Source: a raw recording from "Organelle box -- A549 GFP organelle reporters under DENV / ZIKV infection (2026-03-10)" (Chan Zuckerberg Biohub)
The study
Live A549 human lung adenocarcinoma cells, each well carrying one GFP-tagged organelle marker, were imaged in 3D every 6 h on a spinning-disk confocal, either uninfected (two replicate wells) or infected with dengue or Zika virus. The collection allows organelle markers and cell appearance to be compared across these conditions.

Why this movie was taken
It is one uninfected control field (well B5) among 29 control fields with this marker; 16 dengue and 16 Zika fields share its layout and fixed contrast. It was not chosen for any event. Left: GFP-tagged G3BP1, a marker for stress granules, as a maximum projection that may not span the cells' whole depth, shown with gamma 0.7; the brightest parts can saturate. Right: label-free phase reconstructed from brightfield, one plane. Scale 0.353 µm per pixel. Only 4 frames, at 0, 6, 12 and 18 h after the first frame; filming began a few hours after virus was added to the infected wells. Cells can move, divide or detach unseen between frames. Bleaching, drift and focus are uncorrected. The machine-predicted nucleus and membrane channels are not shown.

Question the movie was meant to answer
Without virus, how are G3BP1-GFP signal, cell shape and cell number distributed in this field, and do they change over 18 h?

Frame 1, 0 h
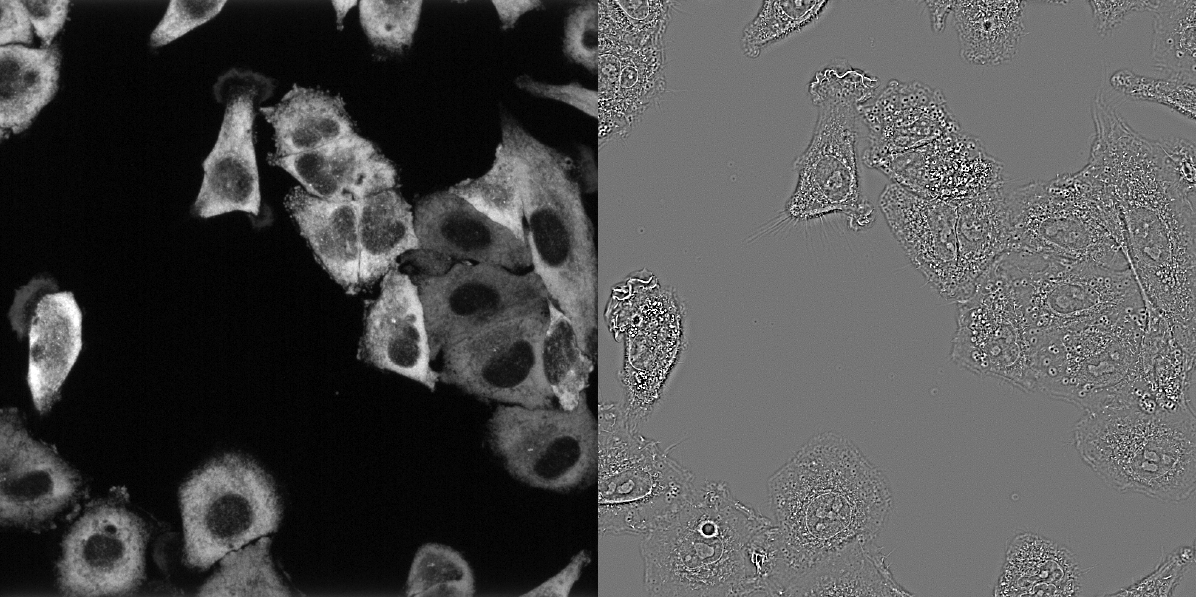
These A549 lung carcinoma cells carry G3BP1-GFP, an RNA-binding protein that reports whether cytoplasmic mRNA is dispersed or condensed. In other work, when stress kinases phosphorylate eIF2α and translation stalls, ribosome-free mRNA accumulates, and G3BP1 binds it and drives its condensation into stress granules. Flaviviruses such as dengue and Zika are reported to interfere with this response, so these uninfected cells set the baseline for granules, shape and number.

The cells now look unstressed: G3BP1 fills the cytoplasm smoothly and is largely kept out of the nuclei, as expected if most mRNA is not condensed. A few cells hold one or several tiny bright specks, too sparse for a clear stress response; they could be small granules or other GFP accumulations. Brightness differs several-fold between neighbours, probably from unequal expression and cell thickness, since the flat, spread cells of the central island are dimmer than its compact ones.

The culture is subconfluent, with an epithelial island, scattered single cells and ample bare substrate. An elongated cell beside the island extends a thin, ruffled lamellipodium at one end and retraction fibres at the other, the polarity of a migrating cell. Phase shows nucleoli and vesicle-rich cytoplasm, and no cell is clearly rounded for mitosis.

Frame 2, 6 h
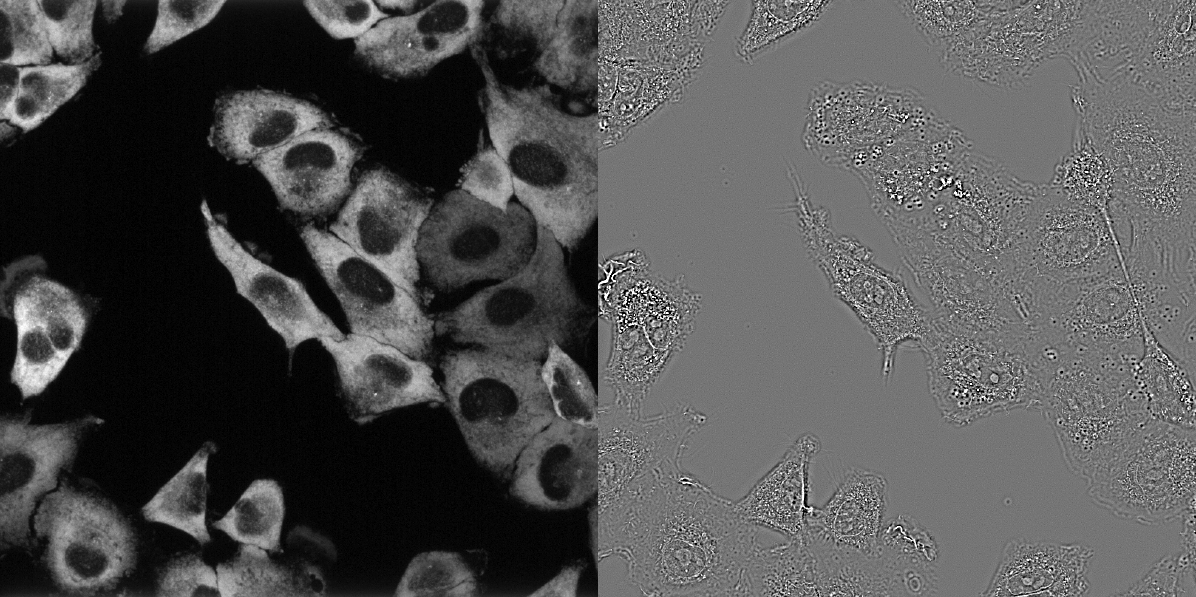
The uninfected cells keep their mRNA-binding machinery dispersed while they spread, move and probably divide. G3BP1 remains diffuse, with no wave of granules. The compact cell low in the island again holds a bright speck; if it is the same one, a lasting GFP accumulation is likelier than a brief stress response.

The compact island cells have spread and flattened, and their nuclei now stand out darker, probably because less cytoplasm lies above and below them in the projection. Their dim neighbours stay dim, which supports unequal expression as well as thickness. A wedge-shaped cell beside these neighbours has instead contracted into a small, thick body with a knobbly edge.

The migrating cell has probably reversed: a spindle-shaped cell now lies along the island and touches it, trailing a tapered tail from its former leading side. Near the bottom, two small angular cells occupy the place of one large rounded-outline cell, probably daughters of a division, though migration between frames is possible.

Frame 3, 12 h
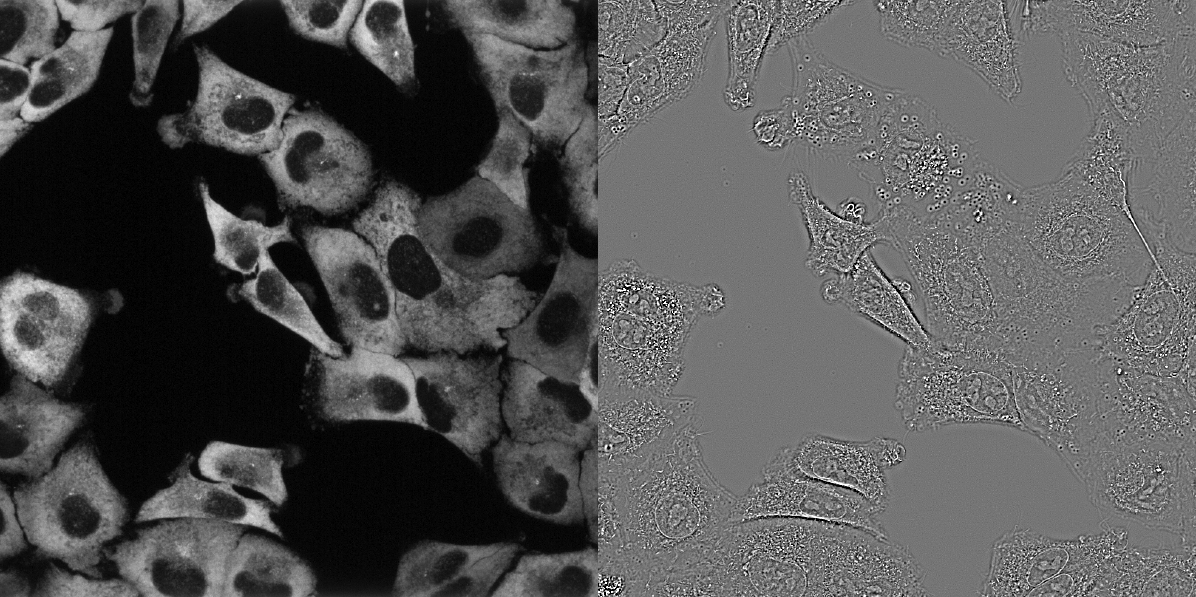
The population keeps growing and rearranging while translation stress stays off: G3BP1 remains diffuse, with only isolated specks in a few cells and no field-wide granule response. Cells now cover about half of the field.

The spindle-shaped migrant has probably divided, because two smaller, tapered cells now touch end to end where it lay. Their nuclei, roughly 90 to 100 µm², are a little over half the area of the migrant's at 0 h, about 170 µm², as expected of daughters. No mitosis was caught, so newcomers remain possible. The suspected daughters near the bottom remain paired, now elongated side by side and pressed, still thick-edged, against large neighbours.

Inside the island, a cell with a large nucleus, about 300 µm², has spread a broad, thin sheet into the space between the dim cells as one of them shifted away. Small round voids in its G3BP1 signal probably mark vacuoles or lipid droplets that exclude cytosol. The wedge-shaped cell has re-extended, smoothed its edge and dimmed, so its contraction was reversible and its earlier brightness owed partly to thickness.

In the upper pair, a nucleus that was already bean-shaped at 6 h is now clearly kidney-shaped around a zone holding specks. Phase shows a dense cluster of vesicles there, as beside this cell's nucleus at earlier times, so organelles gathered around the centrosome and Golgi may be indenting it.

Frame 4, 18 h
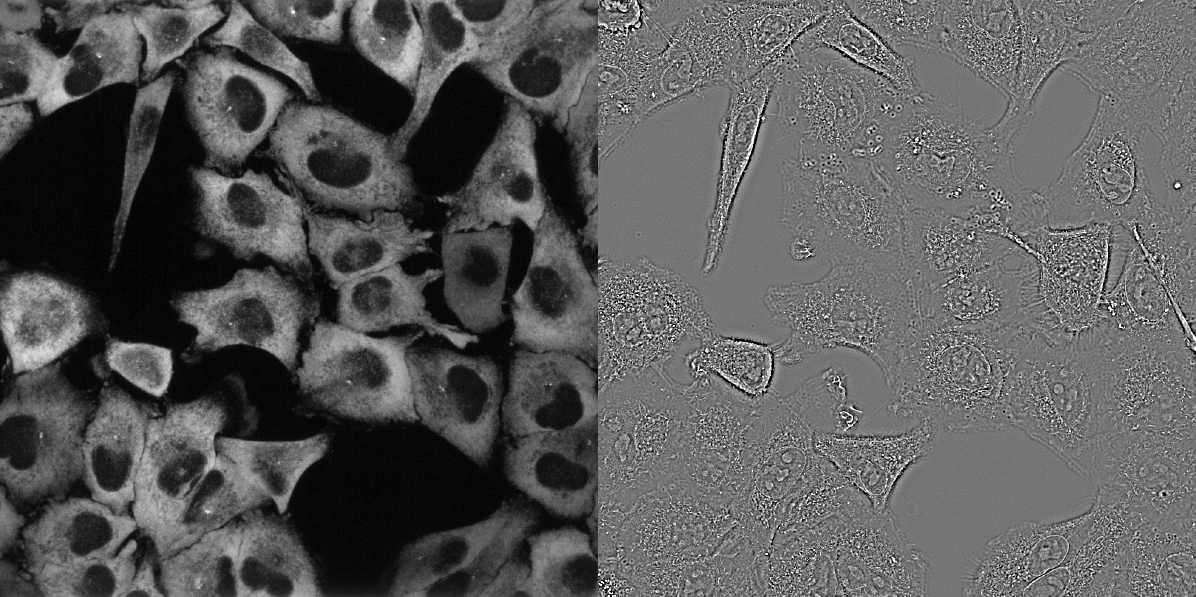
The uninfected culture ends 18 h having made its largest gain on bare substrate, with no stress-granule response. Cells now cover about 63% of the field, up from half at 12 h, as more cells crowd in along the upper edge and others pack the lower side, where the gap below the bright isolated cell has largely closed. G3BP1 remains diffuse and mostly cytoplasmic. Only isolated specks appear, including one beside a nucleus low in the island, arguing against widespread mRNA condensation.

The thin sheet with the large nucleus is no longer recognisable, and two smaller, matched cells lie side by side near its former place. Their nuclei, each roughly 160 to 170 µm², together about equal the sheet cell's, and hold more G3BP1 signal, so it has probably divided. Contraction of the sheet and its elongated neighbour is the alternative, since the dim neighbour's nucleus also lost about a quarter of its area as that cell shrank.

Two broad, ruffled cells now hold the island's free edge, where the tapered pair lay. They may be that pair, re-spread after division. But if the sheet cell did divide, its elongated neighbour must also be accounted for and could be one of them. A small, bright, thick cell that now bridges the gap toward the large cell opposite the island could then be one of the tapered cells; its origin is not shown.

The dim neighbour has become an angular body with retraction fibres but stays dim, so low G3BP1-GFP expression probably outweighs thickness there. The kidney-shaped nucleus now looks nearly oval with a shallow notch, suggesting a partly reversible indentation.

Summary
G3BP1 binds RNA and, in other work, helps condense untranslated mRNA into stress granules when translation stalls (PMC10824102). In these uninfected cells it stayed diffuse in the cytoplasm and largely out of nuclei at all four times, with only isolated specks, so there was no sign of a stress-granule response. Meanwhile the culture remodelled and partly filled its bare substrate, covering about 35, 43, 50 and 63% of the field in turn. From 0 to 6 h, compact island cells spread and flattened, their nuclei darkening in the projection, while a migrating cell came to lie along the island. One large cell near the bottom was replaced by two small ones, probably daughters. By 12 h two tapered cells with small nuclei occupied the migrant's place, and one island cell formed a broad, thin sheet. By 18 h broad, ruffled cells held the free edge, and two smaller matched cells, probably daughters, lay near the former sheet. More cells had come in along the upper edge, and the lower side had filled. Contraction and re-spreading looked reversible. No mitosis was caught, so division and migration cannot be fully separated.

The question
Partly answered. All four frames show G3BP1-GFP diffuse and mostly cytoplasmic, varying several-fold between cells, with a few specks and no sustained granule response. Bright specks numbered 13, 11, 20 and 21, which tracks the growing cell area. By contrast, the same measure rose from 18 to 126 in one dengue field and from 10 to 169 in one Zika field of this set, where some cells hold many bright granules, so a strong response would have been seen here. The brightest signal fell by about a sixth while the median held nearly steady, as in another field of this well; spreading of bright cells, bleaching or focus could contribute, so this need not mean less protein. Shapes ranged from flat island cells to spindles, and many individual cells changed shape in every interval. By rough count, cells in view, including those cut by the edge, rose from about 30 at 0 h to just over 40 at 18 h, through division, immigration or both. Six-hour gaps would miss brief granules, and one field cannot give the well-wide distribution.

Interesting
First, specks recur beside nuclei, including near indented ones (12 and 18 h). They may be lysosomal or centrosome-associated GFP accumulations rather than stress granules. Their position is fairly clear, their identity unknown. Testing would need TIA1, LAMP1 and γ-tubulin staining, and cycloheximide, which should dissolve true stress granules.

Second, the bright, isolated cell at the left appears to hold two adjacent nuclei at 6 and 12 h. At 18 h G3BP1 outlines them only faintly, but phase still shows two; at 0 h they are not distinct. It could be binucleate after failed cytokinesis, have one lobed nucleus, or be two tightly joined cells. My confidence is moderate and favours two nuclei; DNA and membrane labels imaged every 10 minutes would decide.

Third, a straight strand in phase runs from the wedge-shaped cell toward a narrow bright neighbour at 0 and 6 h. A similar one remains at 12 h, and at 18 h a thicker one runs along much the same line to the edge of the field. It may be a tensed tail, a late cytokinetic bridge or a membrane nanotube; if it is one structure, lasting 18 h makes a brief bridge less likely. The strand is clear, its nature uncertain. Actin, tubulin and midbody staining in full 3D, plus laser cutting to test tension, could separate these.

